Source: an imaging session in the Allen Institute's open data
# Interneurons that prefer a blank screen: two inhibitory populations take turns in mouse visual cortex

Near the surface of this mouse's primary visual cortex, most inhibitory neurons grew more active when an image failed to appear. They climbed in the gaps between pictures, stayed high through minutes of blank grey, and sank during a film, even as the mouse broke into its fastest sprints of the session. A smaller, deeper population did the reverse.

Such climbing is known from one class of interneuron, and it is usually tied to familiar images and read as expectation or surprise. This session complicates that reading in two ways. The climb was present within minutes, on the day scheduled for new images. And the same cells already favoured a blank screen before the task had begun.

## The circuit and the experiment

Cortical inhibition comes from several classes of cell. Parvalbumin (PV) cells inhibit the cell bodies of excitatory neurons, and somatostatin (SST) cells inhibit their dendrites. Cells containing vasoactive intestinal peptide (VIP) are commonest in the upper layers and mainly inhibit SST cells, which inhibit them in return. Layer 1 has further types, such as neurogliaform cells. In visual cortex, VIP cells favour weak stimuli and are suppressed by high contrast, while SST cells have the complementary preference (Millman and colleagues, eLife, 2020).

Here inhibitory neurons of all classes carried the calcium indicator jGCaMP8s, so their behaviour can be compared directly, but no cell's class is known. Eight planes, 26 to 294 µm deep in a column 400 µm wide, were imaged about 11 times a second in one adult male. They yielded 432 neurons, counting cells seen in two planes once and leaving out those at the edge of the field. Activity is given as a percentage of each cell's mean brightness above the surrounding tissue, whose glow is subtracted. That tissue reached half its visual response about 60 ms after image onset, both early and late in the session. Many cells drifted in brightness over the hour, so long periods are compared with their neighbours.

For an hour the mouse watched natural images flash for 250 ms every 750 ms. It earned water by licking when the image changed to another of the eight. On 146 occasions a flash was omitted. Five minutes of grey screen came before and after the task, and ten showings of a 30-second film ended the session. In this protocol the session introduces a second image set after training on a first, although the recording cannot confirm what the mouse had seen before. The animal was restless: it ran for 86% of the task and aborted 781 of 949 trials by licking early.

## 1. A blank splits two populations, one mostly above the other

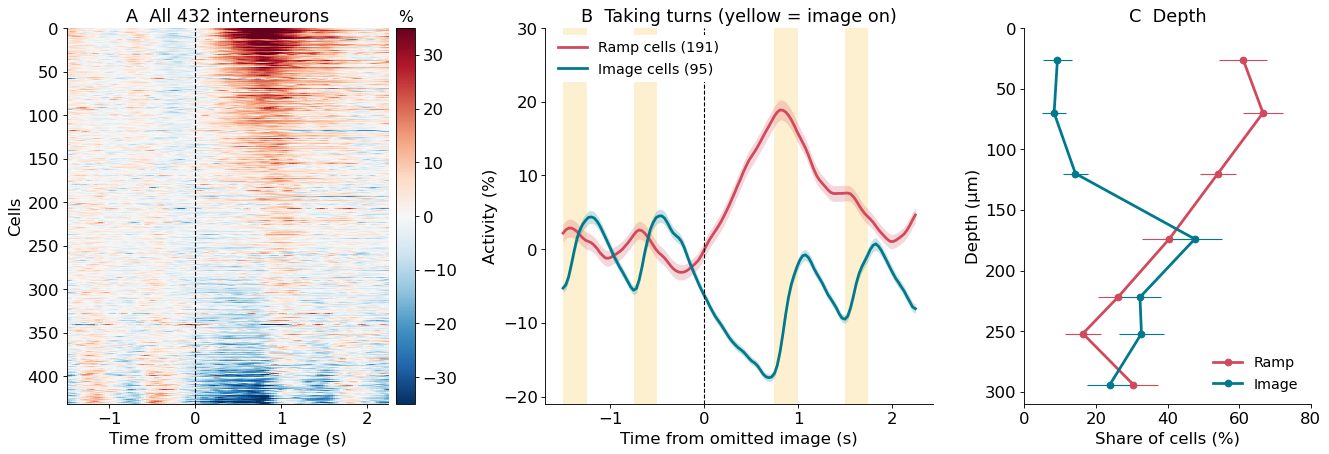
When a flash was omitted, 191 cells (44%) became more active, by 16.5% on average. I call these ramp cells. Another 95 (22%) fell, by 13%. Nearly all of these (87) were excited by ordinary flashes, and I call them image cells. The remaining 146 did neither, although 95 of them also responded to flashes. The names mark the two ends of a continuum (panel A), and the shares become about 49% and 16% if less of the surrounding glow is subtracted. But a cell's place on the continuum was firmly fixed. Omission responses in the first and second halves of the task correlated at 0.92 across cells.

In ordinary cycles the two populations were staggered, with peaks about 0.2 s apart (panel B). Image cells peaked about 0.30 s after a picture appeared, just after it vanished. Ramp cells reached their low point at about 0.48 s, rose through the rest of the gap, and turned down about 0.08 s into the next picture. When no picture came, they kept rising until one did. Brisk responses to the disappearance itself were rare. Only 19 cells responded to the end of an image without responding to its start, and 15 of them did so for the same image.

The balance shifted with depth (panel C). Down to 128 µm, 60% of cells were ramp cells and 11% were image cells. From 174 µm down, the shares were 27% and 34%. The gradient held among the brightest cells, so it is not just a matter of deep cells being harder to see.

Timing and depth suggest that many ramp cells are VIP cells, and that image cells are SST and PV cells. Yet 33 of the 54 cells in the topmost plane, in layer 1, also ramped. VIP cells are a minority in that layer, so I suspect that other classes share the behaviour. Whatever their classes, the active interneurons lie nearer the surface when the screen stays blank.

## 2. The ramp looks partly like release from suppression

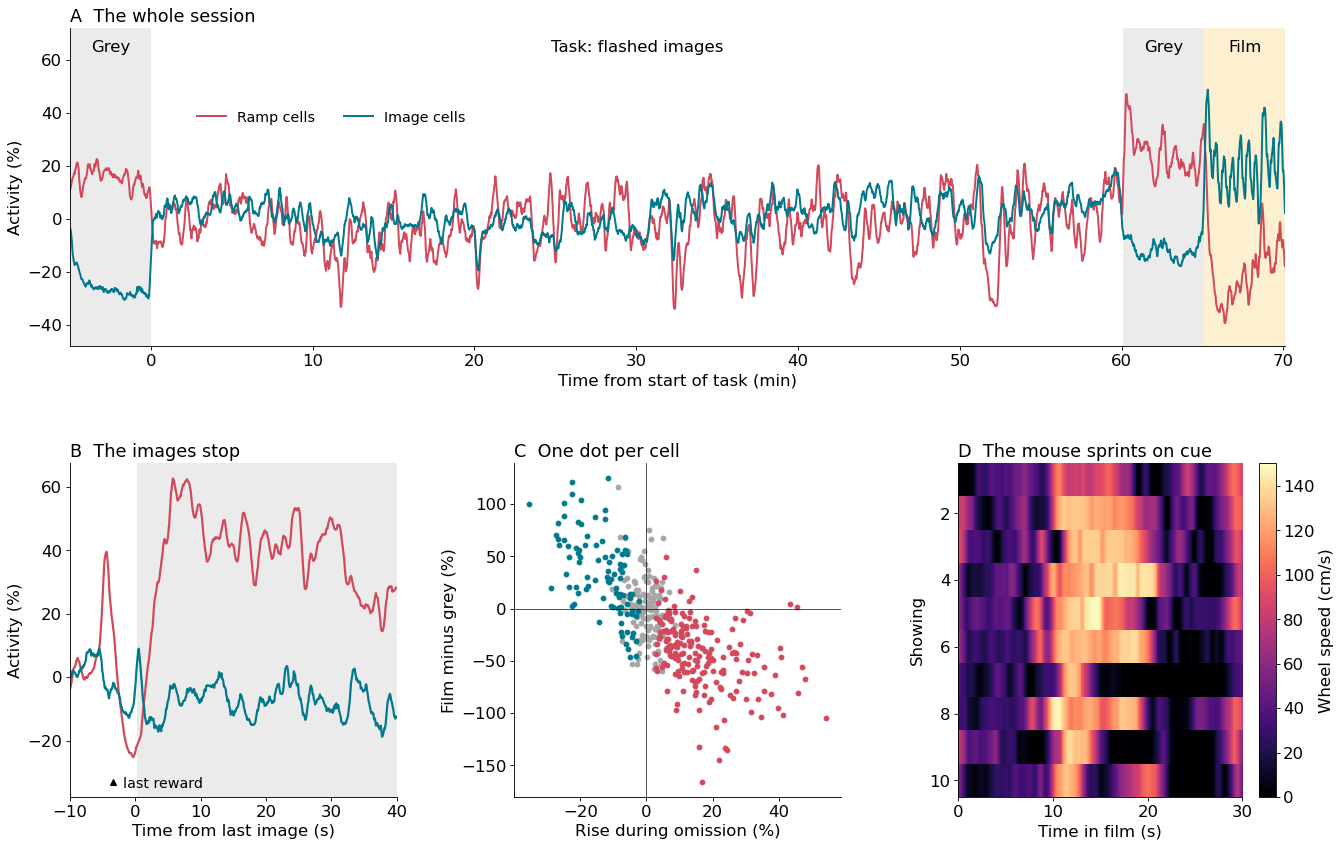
A pure surprise signal should need a broken expectation and should vanish once the blank becomes the norm. The ramp cells' activity failed both tests. They began to rise about 0.24 s before the missing image was due, too early for surprise, though not for anticipation. When the flashes stopped for good, they rose for almost six seconds, to about 60% above their session mean (panel B). That was a single event, and its start coincided with the mouse resuming its run after a reward. But the cells then settled at a raised level. Over the five minutes of grey, 85% of ramp cells were more active than in the last five minutes of the task, and the group stood 22% higher. Comparing only moments of similar running speed left a difference of 20%.

The opening grey period is more telling, because no image had yet been shown that day (panel A). Ramp cells were already 15% more active then than in the first five minutes of the task, and image cells were 32% less active. Across all cells, this early preference for grey predicted the later omission response with a rank correlation of 0.59.

The simplest mechanism is that ramp cells receive a steady drive which pictures interrupt, perhaps by way of the image cells. An omission then gives them time to recover towards their blank-screen level. Recovery cannot be the whole story, however. The climb steepened after the image was due, from about 14% to 24% per second. When the mouse was running, the cells had reached their blank-screen level by the end of an omission and were still climbing fast. Activity also overshot for about half a minute after the task ended. Either expectation or a rebound from inhibition could supply this excess.

## 3. A film suppresses ramp cells even during a sprint

The film pushed the populations furthest apart. Compared with the preceding grey screen, 93% of ramp cells lost activity and 81% of image cells gained it. The group means moved by −44% and +32%. A cell's response to one missing flash predicted its response to five minutes of film remarkably well (rank correlation −0.75, panel C above).

The mouse did something unexpected here. About ten seconds into every showing it bolted (panel D). The wheel averaged 99 cm/s between the 11th and 19th seconds, against 32 cm/s in the first eight. Speed profiles correlated at 0.56 between showings, whereas randomly shifted profiles never exceeded 0.25. Something in that scene evidently set off the run, possibly an attempt to escape.

In the task, ramp cells were more active when the mouse ran faster (median correlation +0.25). In the film the relation reversed (−0.26), and they fell to 32% below their mean during the fastest sprints. Scene and sprint are confounded, but even at ordinary running speeds the cells stood 39% lower in the film than on grey. A shift of focus is an unlikely cause. Seventy-two cells were seen in two planes 10 µm apart, and their two views changed together (correlation 0.89).

The film's opening was an exception. For its first ten seconds, ramp cells stayed 27% above their mean, close to their grey-screen level, against 16% below for the same footage in later showings. Image cells, in contrast, rose at once. Ramp cells dropped below their mean only during the first sprint, and they recovered as the sprints shortened, from 29% below in the second to sixth showings to 13% below in the last four. Suppression therefore does not follow automatically from contrast on the screen. My guess is that the mouse's agitation deepened it.

## 4. The ramp arrives early and depends on what the mouse is doing

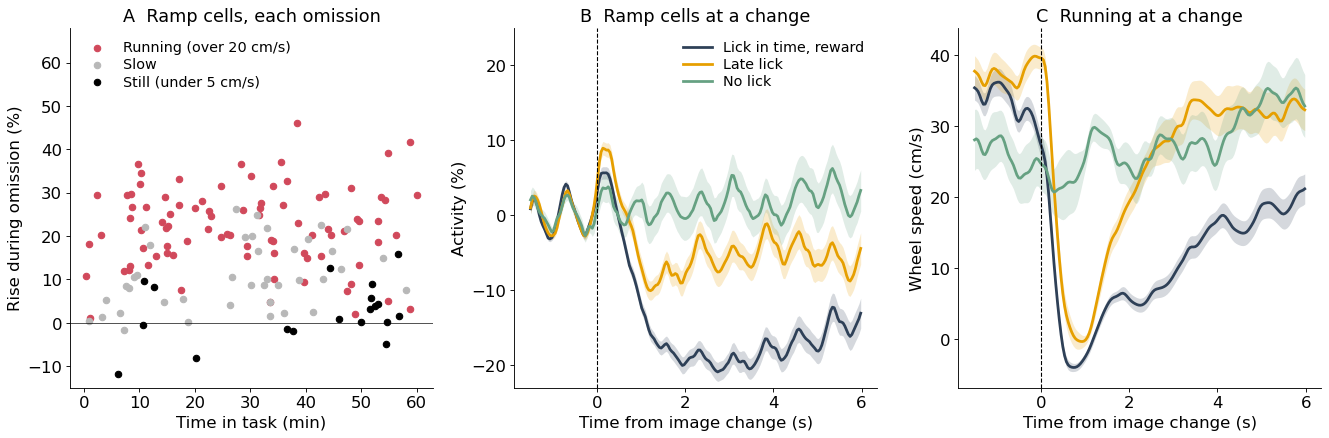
Garrett and colleagues (eLife, 2020) found that VIP cells ramp between familiar images but are driven by novel ones, with little activity during omissions. One might therefore expect the ramp to be absent on this day, or to grow over the hour. Instead it appeared early and then held steady (panel A). With the mouse running, omissions raised ramp cells by 20 ± 3% in the first ten minutes and by 22 ± 1% thereafter (mean and standard error). There was no overall trend across the 146 omissions (rank correlation −0.03).

Very fast learning remains possible. The eight omissions of the first five minutes raised the cells by only 10%, against about 18% expected from the mouse's running at those moments. But if familiarity builds this ramp, ten minutes are enough. Alternatively, labelling every class may have revealed cells that ramp regardless of experience.

Behaviour mattered more than time. The rise was 22% when the mouse ran faster than 20 cm/s, 11% at intermediate speeds, and 2.5% when it was nearly still. Running alone did not produce it, since ordinary flashes at the same high speeds gave a rise of under 1%. Nor did the mouse speed up during omissions. A full ramp needed both a blank screen and an active animal, as expected if a drive linked to locomotion or arousal, perhaps cholinergic, is unmasked when visual inhibition lifts.

This mouse rarely stopped except to lick, and 18 of the 19 stationary omissions included licks. Stopping seems to matter more than licking or water, however. When the mouse ran fast, the ramp was 22% with or without a lick around that time, and when it stood still the ramp was small even without a recent reward. Brief stops on the grey screen, where no water came, lowered ramp cells by 5 to 7%, much as unrewarded stops did in the task (7.5%).

## 5. A changed image recruits both populations

Image changes briefly drove both populations together. In 211 cells (49%), a picture evoked more activity when it had just replaced another than when it was a repeat; only 16 cells showed the opposite. The population response rose from 2.9% to 8.1%. Among the enhanced cells were 99 ramp cells, whose group barely responded to repeats. Repeats that the mouse mistakenly licked at gave no such boost, so it was not a product of licking. A likely source is excitatory input that has adapted to the old picture but not to the new one.

The boost did not predict success. The mouse was rewarded on only 70 of 141 scored changes, yet on 51 of the 71 misses it braked and licked just too late, at a median of 0.86 s against a 0.75 s deadline. Only 6% of comparable repeats drew a lick so soon after the deadline. On the late trials it had been running faster, at 40 rather than 29 cm/s (panel C). The boost was largest on these late trials (6.8%), and similar on hits (4.0%) and on changes the mouse ignored (3.8%). Running speed accounted for about half of the difference between late trials and hits. Most misses therefore seem to have been failures to stop in time.

After a reward, ramp cells fell by 18% and stayed low for seconds while the mouse slowed and drank (panel B). They fell by 7% after a late lick, and not at all when it ran on without licking.

Novelty may have left one small mark. The first appearances of seven of the images drew twice the usual boost (10.3% against 4.9%). Five of those coincided with free warm-up rewards, however, so this is only a hint.

## 6. Ramp cells keep a trace of the last image

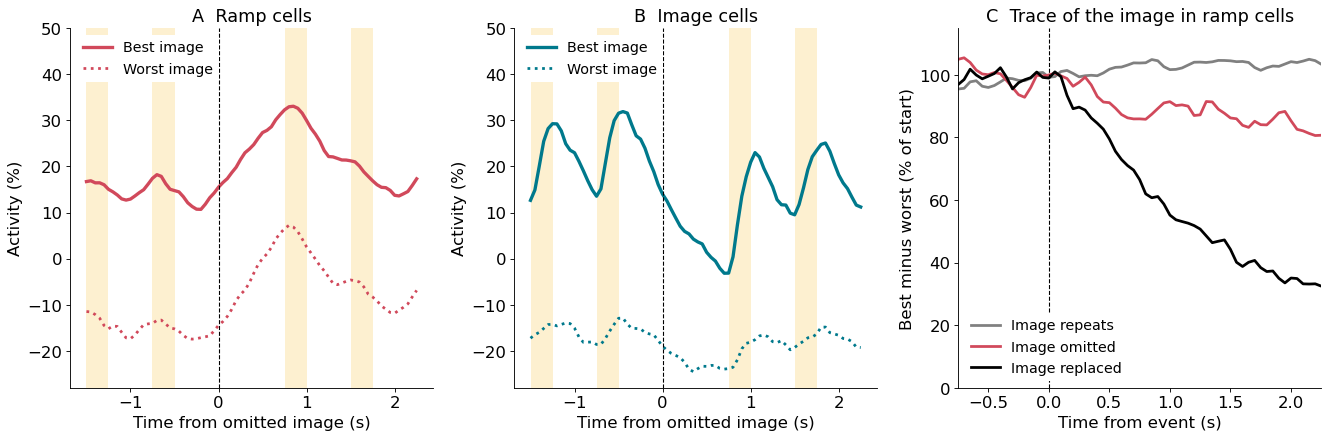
Almost every cell (418 of 432) distinguished among the images, after allowing for running, licking and slow drift. Ramp cells did so chiefly by holding a different standing level for each repeating image (panel A). Their best and worst images differed by about 30%, nearly twice the size of the omission ramp. They did not all agree: every image was the favourite of some, although two images claimed about half the group.

These preferences were stable. A cell's profile over the eight images correlated between the two half-hours at a median of 0.77 for ramp cells and 0.88 for image cells. Interleaved stretches of the task agreed only slightly better (0.79 and 0.92), so any retuning as the images grew familiar was modest.

During an omission the ramp rode on top of the standing level, and it was no larger after the best image than after the worst. At the end of the blank, over a second after the last picture, ramp cells retained 86% of their best-to-worst difference (95% interval, 73 to 98%). Their joint activity late in the blank identified that picture, which was also the one omitted, on 77% of held-out omissions, where chance is 12.5%. Running and licking identified it on 13%. With familiar images and a different indicator, VIP omission activity has been reported to carry no such information (Najafi, Russo and Lecoq, iScience, 2025).

Lingering calcium explains much of this. Image cells, which were fading throughout the blank, retained 65% of their difference (panel B) and identified the image about equally well. Ramp cells may add something more, because their difference could decay faster, falling to 67% in the same time when a new image replaced the old (panel C). Their estimated firing during the blank was also about 1.6 times higher after the best image than after the worst, although the much quieter image cells showed at least as large a ratio. Slow inhibition or adaptation left by each picture could hold such a trace. Nothing here shows that it is a prediction, or that the mouse uses it.

## 7. Ramp cells fluctuate together, and few cells oppose them

With the effects of image, running and licking removed, pairs of ramp cells still fluctuated together from flash to flash (mean correlation 0.16, against 0.06 for pairs of image cells). The coupling spanned planes and weakened only modestly with distance, from 0.17 within 75 µm to about 0.13 beyond 250 µm. That suggests a widely shared input, probably including arousal that the wheel does not register.

There was finer structure too. Ramp cells that would go on to prefer the same images were already more correlated during the opening grey screen (0.10) than those with opposite preferences (0.02). Their preferences thus seem to follow connections or cell types that were in place before the day's first image.

The fluctuations showed no simple seesaw. If mutual inhibition dominated, the two populations should move in opposition from flash to flash. Instead, ramp and image cells were weakly positively correlated (0.05). Only 22 cells, 20 of them image cells, moved against the superficial ramp cells. Most were dim, and only about ten remained when less of the surrounding glow was subtracted. Any mutual inhibition between the populations is therefore weak or masked by the input they share.

## What this suggests

In this one mouse, two influences shaped inhibition. Behavioural state moved most interneurons together, while the presence of a picture decided which population led. Superficial cells led when the animal was active and the screen was empty, and deeper cells led when there was something to see. If the superficial cells disinhibit excitatory neurons, as VIP cells do, the arrangement would raise cortical sensitivity whenever a moving animal has little visual input. That function is a guess, since no excitatory cells were recorded and no connection was tested. What the session does show is that a large omission response can come from cells that prefer a blank screen whether or not an image is due.

